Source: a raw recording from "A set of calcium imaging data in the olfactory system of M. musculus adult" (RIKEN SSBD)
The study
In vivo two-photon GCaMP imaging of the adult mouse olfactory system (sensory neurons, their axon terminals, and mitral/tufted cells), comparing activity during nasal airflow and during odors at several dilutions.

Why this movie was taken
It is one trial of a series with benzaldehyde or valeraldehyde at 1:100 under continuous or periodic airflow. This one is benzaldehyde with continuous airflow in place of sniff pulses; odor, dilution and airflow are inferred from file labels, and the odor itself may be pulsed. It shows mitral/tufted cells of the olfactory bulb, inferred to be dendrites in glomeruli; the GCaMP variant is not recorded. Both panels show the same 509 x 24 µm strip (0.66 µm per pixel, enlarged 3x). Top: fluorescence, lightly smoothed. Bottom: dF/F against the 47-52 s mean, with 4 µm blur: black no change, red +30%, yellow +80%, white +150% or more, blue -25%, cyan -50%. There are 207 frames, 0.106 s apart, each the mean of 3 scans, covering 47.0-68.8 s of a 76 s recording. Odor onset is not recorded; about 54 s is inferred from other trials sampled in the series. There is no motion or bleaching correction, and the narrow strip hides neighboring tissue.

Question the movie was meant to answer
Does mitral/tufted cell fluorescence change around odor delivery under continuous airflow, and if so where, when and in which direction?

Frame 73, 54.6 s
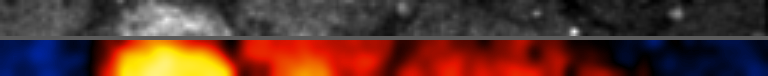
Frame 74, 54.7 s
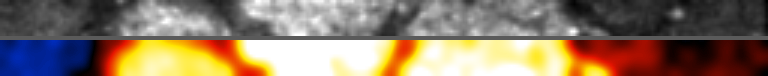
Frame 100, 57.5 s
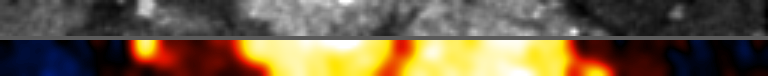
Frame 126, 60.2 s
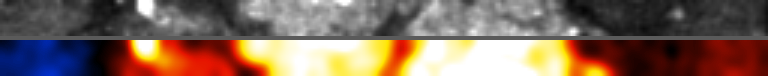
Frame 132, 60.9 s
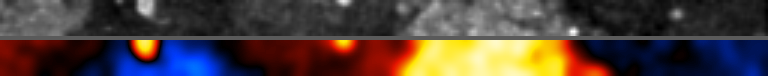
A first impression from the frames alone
The earliest glomerulus adapts most, then is suppressed for about six seconds. Seen: this tuft is near full response at 54.6 s while the mid-strip tufts have risen only 20-30%, and the notes find it leads the nearer one by about 0.1 s at each pulse. Its peaks shrink from about 100% to 32%, troughs dip below baseline before the train ends (59.4 and 60.0 s), and it then sits 20-25% down until about 66.5 s. Early onset, strong fatigue and long undershoot together suggest a high-sensitivity receptor whose sensory neurons adapt or enter depolarization block and then lose their tonic, perhaps airflow-driven, output. Intraglomerular inhibition is the alternative. Suppression appearing between pulses favors a process that builds during the odor rather than a purely odor-off event.

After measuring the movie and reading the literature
Fast odor-responding unit fades, then goes dark
In one strip of mouse olfactory bulb, the unit whose response rises fastest to benzaldehyde faded with each odor pulse and then went dim, nearly to background, for about six seconds in 3 of 3 trials; similar behavior is already published for the most odor-sensitive units.

What could not be tested comes first. Nothing here measures sensory axons, dilution was not varied, and one test I relied on, extrapolating decays between pulses, failed its control and is withdrawn.

A glomerulus gathers inputs of one odorant receptor and the dendrites of mitral and tufted cells that relay them. In this strip, one of them (B) responds to ten benzaldehyde pulses with peaks falling from 96% to 34%, then sits about 25% below baseline, recovering from about 66.5 s but not fully by 68.8 s. Suppression of this tuft occurs in 3 of 3 benzaldehyde trials and 0 of 2 valeraldehyde trials with continuous airflow; the periodic valeraldehyde trial shows a weaker dip.

Could processing have made it? Three-scan averaging limits timing to about 0.1 s, so small lags are uncertain, but cannot make a seconds-long dip. The black level changes its depth (-0.22 to -0.29), not its presence, and the color panel agrees at -0.27. Shift is at most 0.5 display px and other tufts stay near baseline or above. The excerpt's end hides full recovery; the thin strip hides neighbors and depth.

The description needs narrowing. B reaches its peak about 0.1 s before C at 10 of 10 pulses in each continuous trial, but its first detectable frame is not earlier. Weak tufts E and F adapt as much and hardly undershoot. With valeraldehyde, B adapts without undershoot, and F undershoots without adapting. Fatigue and undershoot are therefore separable.

When does suppression begin? In periodic trial 123 B falls below baseline by the third cycle, bottoms near -39%, and rebounds after the odor, so in that 1 of 3 trials it is not an odor-off event. In the other two, only late troughs dip, by at most 8%. B's minimum lies close to the dark gap beside it in all three trials; I infer that its tonic activity nearly stops.

The reader's mechanism has a close precedent: PMC11633753 reports fast adaptation, a fall below baseline and rebound in the most sensitive glomerulus, also in sensory terminals, and models depolarization block. I put sensory origin at 50%. Bulb inhibition (28%) stays open: PMC11908152 favors it, and a bright spot in B rises while the tuft fades in both continuous trials. Lateral inhibition from D is unlikely: B recovers in trial 123 while D stays active.

Commitment: observation confirmed for one tuft; mechanism untested; a new example of known behavior. The airflow-dependent timing rests on one trial. The probable source paper could not be read.

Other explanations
1. Inhibition within the bulb (intraglomerular, presynaptic), 0.28. For: the bright spot rises as the tuft falls in 2 of 2 continuous benzaldehyde trials, as an interneuron might (identity unknown); undershoot without adaptation in F; PMC11908152 explains similar behavior this way. Against: in trial 123 the spot falls with the tuft (cycle means 0.33 to -0.31); PMC11633753 found the same response shape in sensory terminals. Not excluded.
2. Lateral inhibition from neighbor D, 0.08. For: D is persistently active only after benzaldehyde, and in the 2 continuous trials B recovers as D declines. Against: in trial 123 D stays near +1.0 at 64-66 s while B recovers to +0.13. Other, unseen glomeruli are not tested.
3. Slow spontaneous or centrifugal drift, 0.08. For: B's starting level varies (98, 107, 140; 100, 130, 98) and B dips again to -0.20 at the end of trial 123. Against: locked to odor in 3 of 3 benzaldehyde trials; pre-odor minima are only -0.017 to -0.036 in them.
4. Direct inhibition of the receptor's basal activity by benzaldehyde, 0.04. Against: B is excited first, at all 10 pulses in trials 120 and 121.
5. Artefact, 0.02: see full report.

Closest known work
Nearest, passages opened: PMC11633753. Mouse mitral/tufted dendrites and sensory terminals; the most sensitive glomerulus adapts fast to strong odor, falls below baseline during it and rebounds; attributed to depolarization block of sensory neurons, with a model. Same: excitation, adaptation, below baseline, rebound (trial 123). Different: ethyl tiglate and hexyl acetate, sustained stimuli, graded concentration; here benzaldehyde pulses at one dilution. Left as new: about 6 s of suppression after a pulsed train under continuous airflow, and the earlier timing in one periodic-airflow trial.
PMC8059884 (passages opened): adapting, suppressive and biphasic glutamate input; mitral/tufted suppression usually goes with reduced glutamate. 
PMC11908152 (passages opened): high-affinity mitral/tufted glomeruli are often non-monotonic with concentration, benzaldehyde among the odors; explained by bulb inhibition.
PMC13066794 (passages opened): glomeruli active in odor are suppressed for seconds after it. Population analysis; argues sensory inhibition alone is insufficient.
PMC13116878 (passages opened): basal glomerular activity depends on sensory neurons, airflow and cholinergic input.
PMC6597857 (passages opened): visible suppression depends on baseline activity.
PMC7335155, PMC4585128 (search summaries only): antagonism in sensory axons; habituation from reduced peripheral input.

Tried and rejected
Decay extrapolation as evidence for hidden suppression: withdrawn, failed its valeraldehyde control. 'Earliest onset': withdrawn, tied or one frame late by a 5 SD threshold. 'Early in general': with continuous valeraldehyde A and E lead B by about 180 ms at the median pulse. 'Adaptation predicts undershoot': rejected by B, E and F. Inflated gray-panel dF/F from the black floor: rescaled, and checked with the color panel. Motion: rejected. The last part of a check's output (trial 126) was cut off and is not used.

